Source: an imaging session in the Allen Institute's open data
# A motor cortex neuron that earned water without becoming more active overall

For fourteen minutes, one neuron in a mouse's motor cortex controlled the animal's water supply. The mouse was rewarded on 59 of 66 trials, although the task was made almost five times harder along the way. That looks like rapid learning, yet the neuron's overall activity never grew, though more of it came to fall within trials. It was already the most active cell in view, and its first three minutes held nearly enough activity to meet the hardest setting.

Of the events measured, drinking shaped the surrounding circuit most. It suppressed a third of the cells, set off an ordered sequence in others, and began with a brief pause in the controlling neuron's firing. At the end, when the mouse ignored the spout and most of the circuit fell quiet, a cell that had been nearly silent fired for half a minute.

## The circuit and the task

The cells lie 150 µm deep in primary motor cortex, in upper layer 2/3. Excitatory neurons in this layer combine sensory and long-range input and pass it to each other and to the deeper output layers. In this six-month-old male mouse they expressed the calcium indicator GCaMP6s. A two-photon microscope followed 139 of them, about 19 times a second, in a field 0.7 mm wide. It also recorded the neuropil, the mesh of axons and dendrites between cell bodies, whose brightness gives a rough measure of overall local activity.

One cell, the conditioned neuron, was coupled to a motorised water port. Each trial began with the port withdrawing and a tone sounding. The brighter the neuron, the faster the port stepped back towards the mouth. If it arrived within ten seconds, a lick released water. After a reward, the next trial waited until the neuron had dimmed. The gain, meaning port speed for a given brightness, was lowered after trials 12, 24 and 36, to 61%, 38% and finally 21% of its starting value.

In a preprint on this task, conditioned neurons were deliberately chosen from among the most active cells. Their responses rose about 2.2-fold over 40 trials while most neighbours changed little (Daie and colleagues, bioRxiv, 2026). How much training this mouse had before is unknown, as is the neuron's usual activity before the task began.

Below, a burst is an episode that raised fluorescence at least 150% above rest. Firing is inferred from fluorescence by discounting the indicator's slow decay. Single spikes mostly go unseen in such recordings (Huang and colleagues, eLife, 2021), so a quiet cell may still be spiking a little.

## The first rewards did not need the neuron to burst

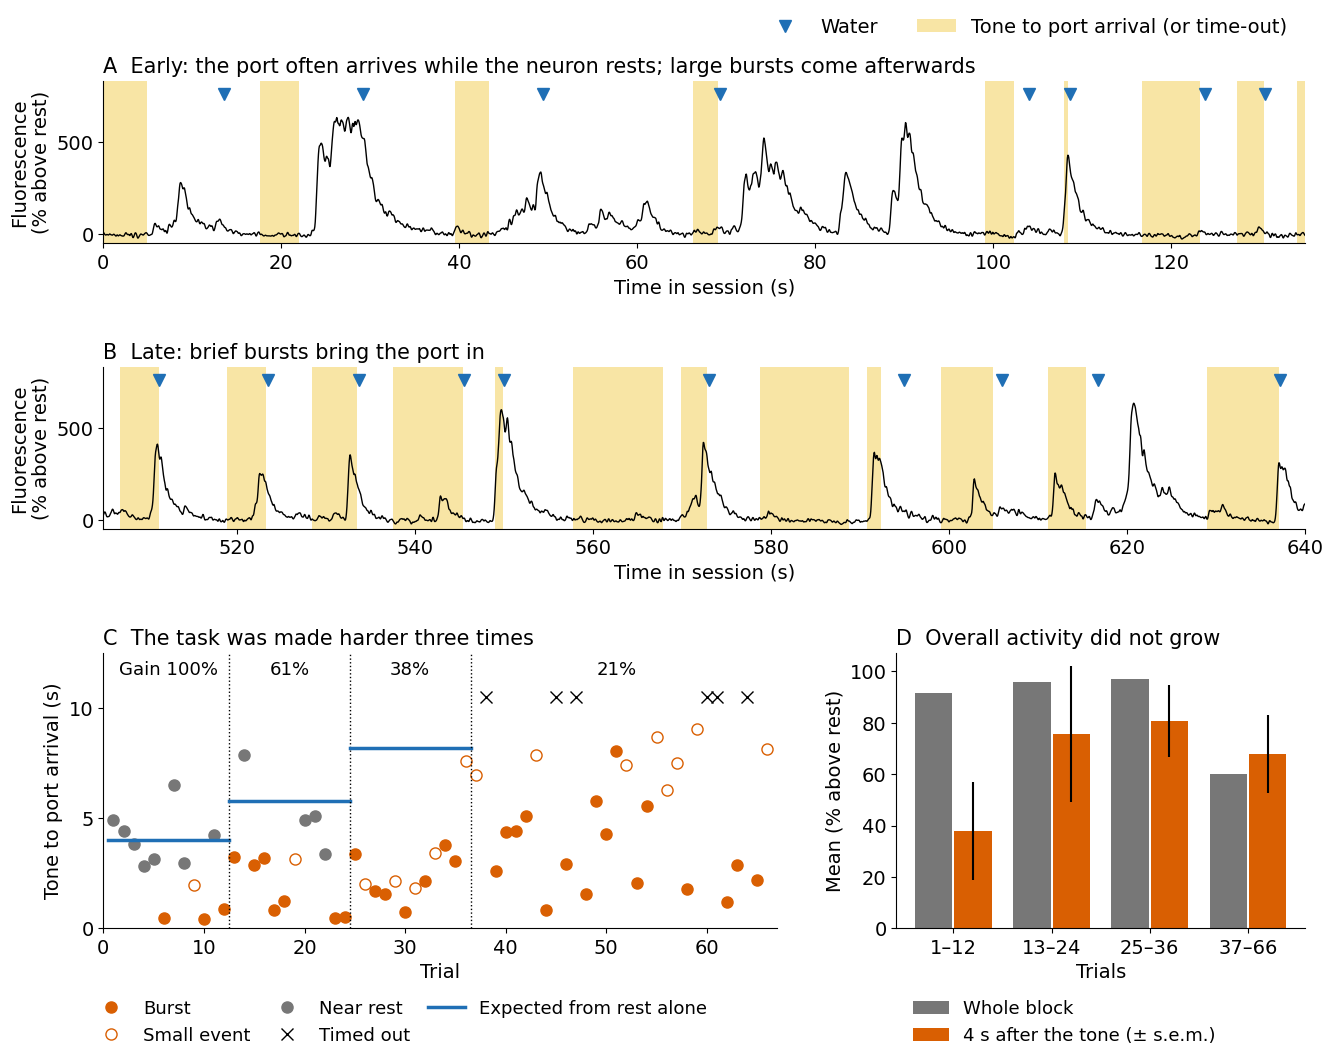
On 8 of the first 12 trials, the port arrived while the conditioned neuron stayed near rest, less than 60% above baseline (panels A and C). The reason lay in the coupling. The threshold for moving the port sat slightly below the cell's resting brightness, so ordinary flicker exceeded it about 65% of the time and the port crept forward.

The neuron's fluorescence and the control rule together reproduce the port's arrival or failure on 65 of 66 trials, with a median timing error of about 0.1 s. Under that rule, resting fluorescence alone would deliver the port in about 4.0 s at the first gain, 5.8 s at the second and 8.2 s at the third. Only at the final gain would it reliably fail.

The neuron therefore gained real control as the gain fell (panel B). Arrivals with the cell near rest numbered eight in the first block of trials, four in the second, and none afterwards. The mouse succeeded on all of the first 36 trials, but in those trials a burst mainly bought an earlier reward. At the final gain the port arrived on 24 of 30 trials, 16 times with a burst and eight times with smaller events, and the mouse left one arrival unclaimed. On the six time-outs the neuron produced no burst. A reward that comes anyway probably gives a circuit little reason to change.

## The neuron's total activity did not grow, but its timing may have shifted

The conditioned neuron produced 66 bursts, between four and six a minute in every block. Its mean fluorescence was 91%, 96% and 95% above rest in the first three blocks, then fell to 60% in the hardest (panel D). Its resting brightness held steady, so fading of the indicator does not explain the fall. Its activity in the second before reward showed no reliable rise either.

Its early activity was already close to sufficient. Played through the hardest setting, from randomly chosen quiet moments, the first three minutes would have delivered the port on 75% of attempts. The neuron actually achieved 80% at that setting. In no block did real trials finish reliably faster than imaginary trials begun at random quiet moments in the same block, although the two overlap, which makes an advantage hard to detect.

Several observations do favour a change in timing. In the four seconds after the tone, fluorescence averaged 38% above rest in the first block, then 76%, 81% and 68% (panel D). That doubling resembles the rise reported in other mice, but it is borderline over so few trials (p = 0.06) and weaker over shorter windows. The median time to arrival fell from 3.1 s in the first block to 2.2 s in the third, despite the lower gain. At that third gain, the activity of the first three minutes would have needed 5.3 s.

Call the period from the port's withdrawal to its arrival, or to time-out, the steering period. Bursts began during steering 1.6 times a minute in the first block, then 9.2 and 10.1 times a minute in the next two. But those rates rest on one, six and six bursts, and the rate fell back to 5.2 in the last block.

The neuron also burst about twice as often in the first 1.2 s of a trial as later in it. That advantage was marginal, vanished over a two-second window and did not grow with practice. The simplest account is that an already active cell, at first oddly quiet during trials, came to spread its bursts into them. One session cannot tell whether that was learning or the mouse settling into the task.

## The neuron's bursts stopped when drinking began

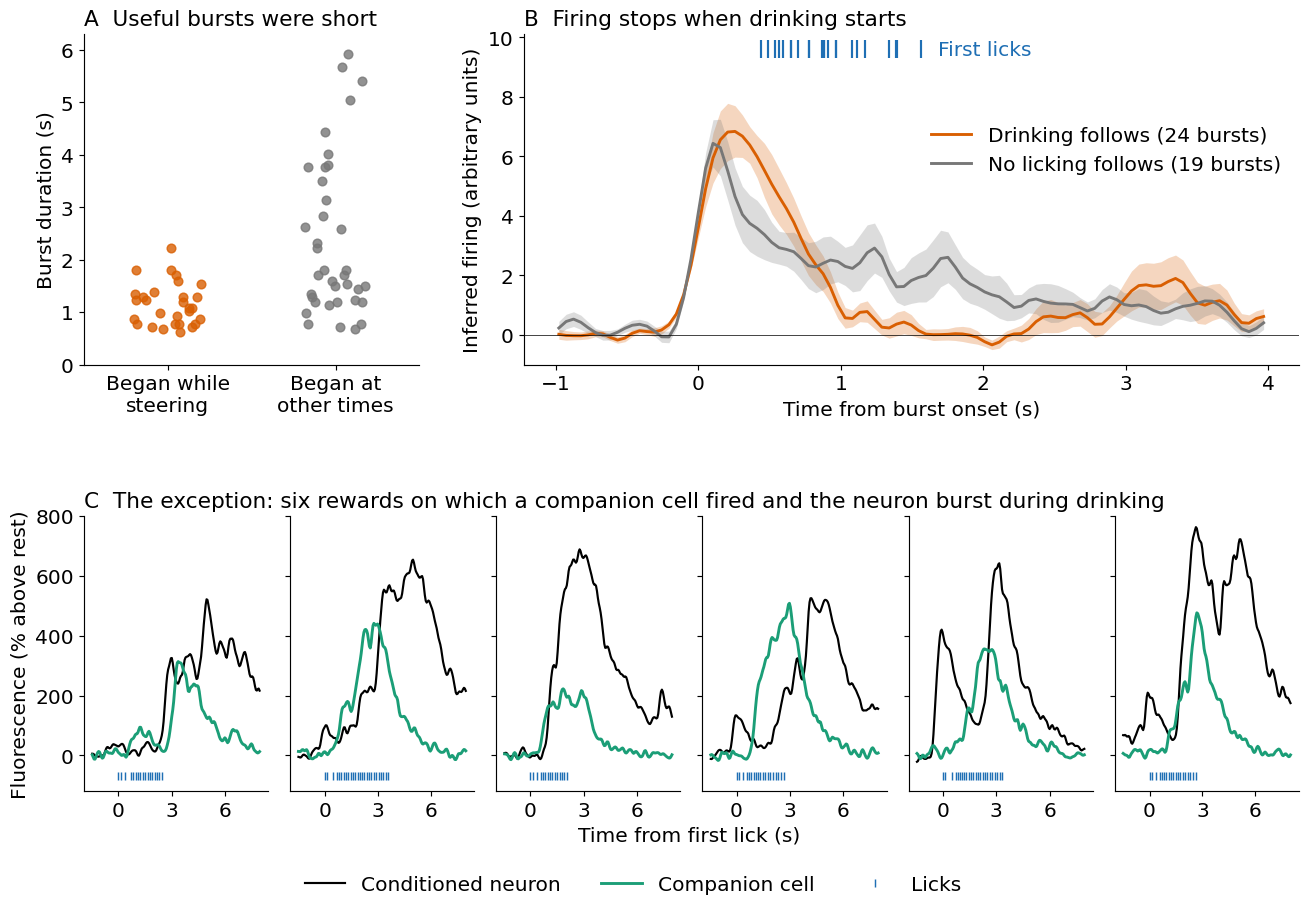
The neuron's longest bursts came at the wrong time. The 29 bursts that began during steering lasted a median of 1.1 s, and none exceeded 2.2 s. All 14 bursts longer than 2.5 s began outside steering (panel A). They lasted up to 5.9 s, typically peaked 630% above rest, and made up 48% of the neuron's burst activity.

Long bursts were costly, because the next trial waited for the cell to dim. When one followed a reward, the next tone came a median of 16 s after that reward, compared with 5 s when the neuron did not burst.

Useful bursts may have been short because success cut them off. Bursts that led promptly to drinking began about as strongly as bursts with no licking after them. Both kinds soon waned, but in the first kind firing collapsed in the last 0.3 s before the tongue touched the port. During the following second it was only 9% of that in the other bursts at the same age (24 against 19 bursts, p < 0.01; panel B). Fluorescence declined smoothly, with a time constant of about 1.1 s, which does not look like a cell jolted out of focus.

The pause lasted only about a second. Over whole bouts of drinking, bursts began nearly as often as at other times, 3.5 against 4.7 times a minute.

One possible mechanism is inhibition recruited as the mouse prepares to lick. In a neighbouring motor area, fast-spiking inhibitory cells start firing before pyramidal cells at lick onset (Giordano and colleagues, Journal of Neuroscience, 2023). Alternatively, the input driving the neuron may simply end when the port arrives. Against both ideas, three bursts during steering were not followed promptly by licking and were short anyway. Bursts during trials could be a different, inherently brief kind of event.

## The neuron fired mostly alone, with occasional companions

The conditioned neuron did not ride a general wave of excitement. The neuropil was no brighter than usual when its bursts began. At most 6 of the other 138 cells reliably increased their firing at those moments, and five decreased it. No cell's fluorescence correlated with the neuron's by more than 0.29. This argues against general arousal as the source of the bursts, though a small, specific movement could have accompanied them.

The eight bursts that began during drinking, all within the first 36 trials, were an exception. Six of them came with a large event in one otherwise quiet cell (panel C). This companion burst only 11 times in the session, and it led the conditioned neuron in five of the six pairings, by 0.2 to 1.4 s.

Across rewards, the companion's peak correlated with the conditioned neuron's activity after the reward (r = 0.65, p < 0.01 allowing for the number of cells examined). Those few events carry the relation, and the rank correlation is only about 0.3. A second, dimmer cell correlated as strongly, and its four largest events all came with bursts that began during drinking.

The first companion typically stayed at rest during the neuron's other bursts, so light leaking between the two cannot explain the pairing. The delays are too long and variable for a simple synaptic relay. My guess is that these cells share an input tied to an occasional action late in a drink.

## Drinking suppressed many cells and ran a sequence through others

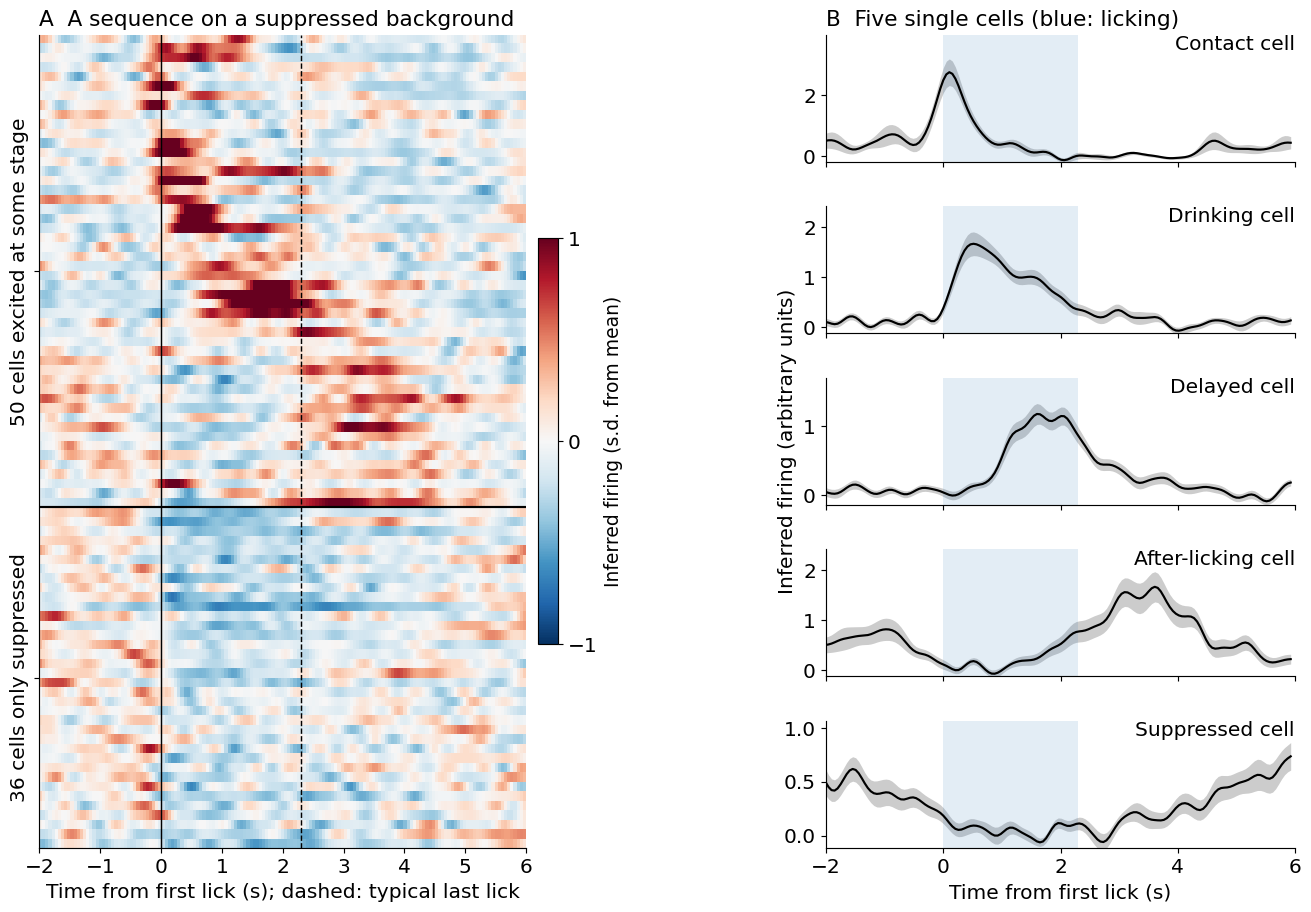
The mouse typically licked 0.2 s after the port arrived and continued for 2.3 s, at about seven licks a second. During these bouts 47 of the 139 cells (34%) were suppressed and 21 (15%) were excited, judged against chance alignments in time. The typical suppressed cell fell to about a quarter of its firing at other times, while the typical excited cell rose 2.5-fold.

Suppression outweighed excitation however much neuropil signal was subtracted: 36 to 74 cells against 20 or 21. It was also present among the 99 cells with the clearest signals, at 43 against 17. Suppressed cells that were already at rest did not dim further, so movement of the brain during licking is an unlikely cause.

The excited cells took turns. Seventeen fired around first contact, the 21 fired during the bout, and 22 fired just after it, with some overlap and 50 cells in all. Panel A orders them using half the rewards and shows their activity on the other half. The order was preserved between the early and late session (rank correlation 0.79).

The stages followed different events (panel B):

- The clearest contact cell peaked 0.1 s after the first lick. It responded at least as strongly on 17 occasions when the mouse touched the port and got no water.
- The most reliable drinking cell peaked at 0.5 s and responded to 90% of rewards. It largely ignored dry contacts.
- Several delayed cells peaked at 1.4 to 1.6 s, and the three tested also ignored dry contacts. The clearest kept time from the start of the bout, shifting only 0.1 s for each extra second of licking (95% interval −0.4 to 0.4).
- The clearest after-licking cell kept time from the end of the bout, shifting 0.8 s for each extra second (0.5 to 1.1).

The sequence therefore looks like a chain of responses to the parts of an action: reaching the port, taking in water, perhaps swallowing, then settling back. Dry contacts lasted a median of only two licks, so the middle cells could need either water or sustained licking. Lick-related cells are known to be common in mouse motor cortex (Ottenheimer and colleagues, eLife, 2023). Here the commonest relation to licking was suppression, which suggests that drinking displaces whatever those cells otherwise take part in.

## Most cells ignored the tone and the previous trial

Only two cells besides the conditioned neuron responded reliably to the tone and the port's withdrawal. No more than three joined it in the second before the mouse went for the water. About ten were more active during steering than at other times between drinks, so any shared effort to drive the port involved a small minority of this patch of cortex.

Forty-eight cells (35%) responded to none of the task events. Some were too dim to judge, but 25 had clear calcium events at other times. Even responsive cells were mostly loosely tied to the task. On held-out trials, the timing of tones and drinks predicted more than 10% of the variance in only 14 cells. The best cell reached 43% and the median cell less than 1%. Unmeasured posture and movement probably account for some of the rest.

The drinking response carried no detectable record of how the water had been earned. Its pattern across cells was similar after a burst and after a nearly effortless arrival (r = 0.83), and its size did not differ. It did not depend reliably on the wait for the port or the time since the last reward.

The conditioned neuron showed no tendency to repeat a success. It burst on 48% of trials following a burst trial and on 53% of the others. It did burst after five of the six time-outs, but these are too few to establish a response to failure. With so few trials, small effects of history could have been missed.

## As the mouse disengaged, a nearly silent cell woke up

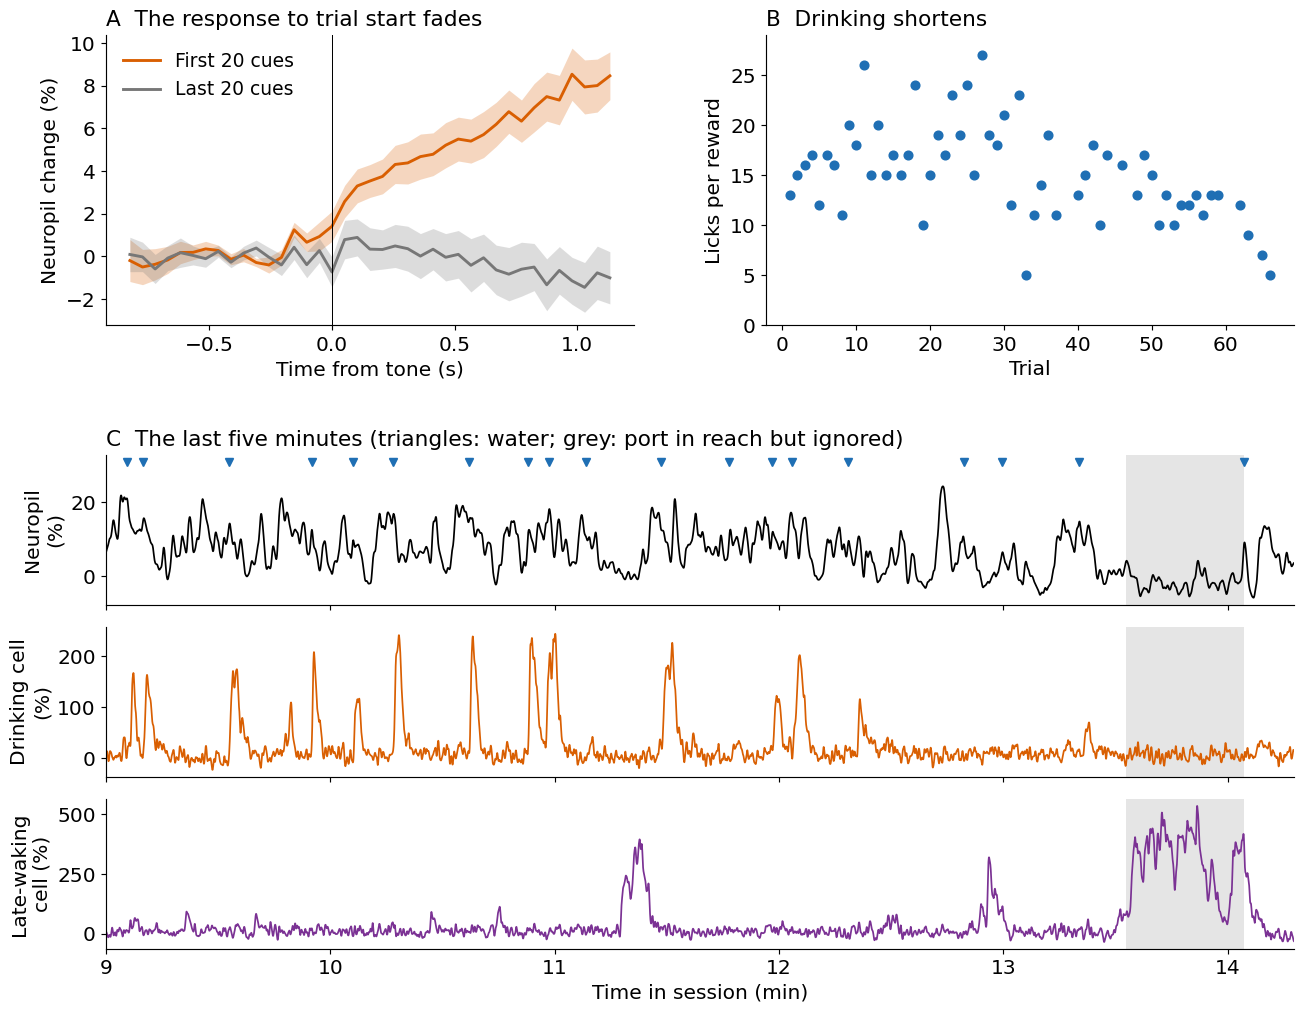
Although few cell bodies answered the tone, the neuropil initially did. It brightened by 4.2% in the first half second on the first 20 cues, but by only 0.3% on the last 20 (panel A; trend across trials, p = 0.002). The decline held after allowing for the preceding interval, outcome and brightness. The two tone-responsive cells did not fade, and the average drinking response was the same on the first and last 20 rewards. What waned was probably a diffuse alerting or movement signal at trial start, whether through time alone or because the port now approached more slowly.

Behaviour waned too. The mouse gave a median of 17 licks per reward in the first 36 trials, 12 over the last ten rewards, and five at the very last (panel B). On the final four rewards, three of the strongest cells in the drinking sequence fell to 12–23% of their earlier responses, while four others kept or increased theirs. Resting brightness across cells was preserved late in the session (median 97% of its early value), which argues against loss of focus.

On the final trial the port arrived and the mouse left it untouched for 32 s. The neuropil dimmed to 10% below its earlier average, and 109 of the 139 cells were below their own average activity, against about 78 in a typical half minute.

One cell did the opposite (panel C). It had produced no burst in the first 11 minutes. It then fired twice during lulls in the neuropil, and through the long wait it averaged 310% above rest, peaking near 500%. It returned to baseline within seconds of the mouse licking again, which makes a dying, calcium-flooded cell unlikely. Earlier lulls had not recruited it, but none of them lasted more than four seconds. Longer lulls appeared only in the last three minutes, and two of those also passed without it.

This cell may mark a state that the mouse entered only late, perhaps prolonged stillness, satiety, drowsiness or giving up on a harder task. A change in neuromodulation, or release from inhibition that is maintained during engagement, could explain it. Both are guesses based on one cell and three episodes. Had the recording ended three minutes earlier, the cell would have been counted as nearly silent.

## What this session adds

In this one mouse, a high success rate came from a forgiving controller and an already active neuron, whose activity shifted somewhat into the trials without growing overall. This does not contradict the learning reported across many animals, because the session was short and the neuron's firing became necessary only at the final gain, as the mouse was losing interest. The clearest measured influence on the circuit was the act of drinking, whose onset also interrupted the conditioned neuron. The late quietening suggests that the animal's state mattered too, although difficulty and time rose together and their effects cannot be separated.

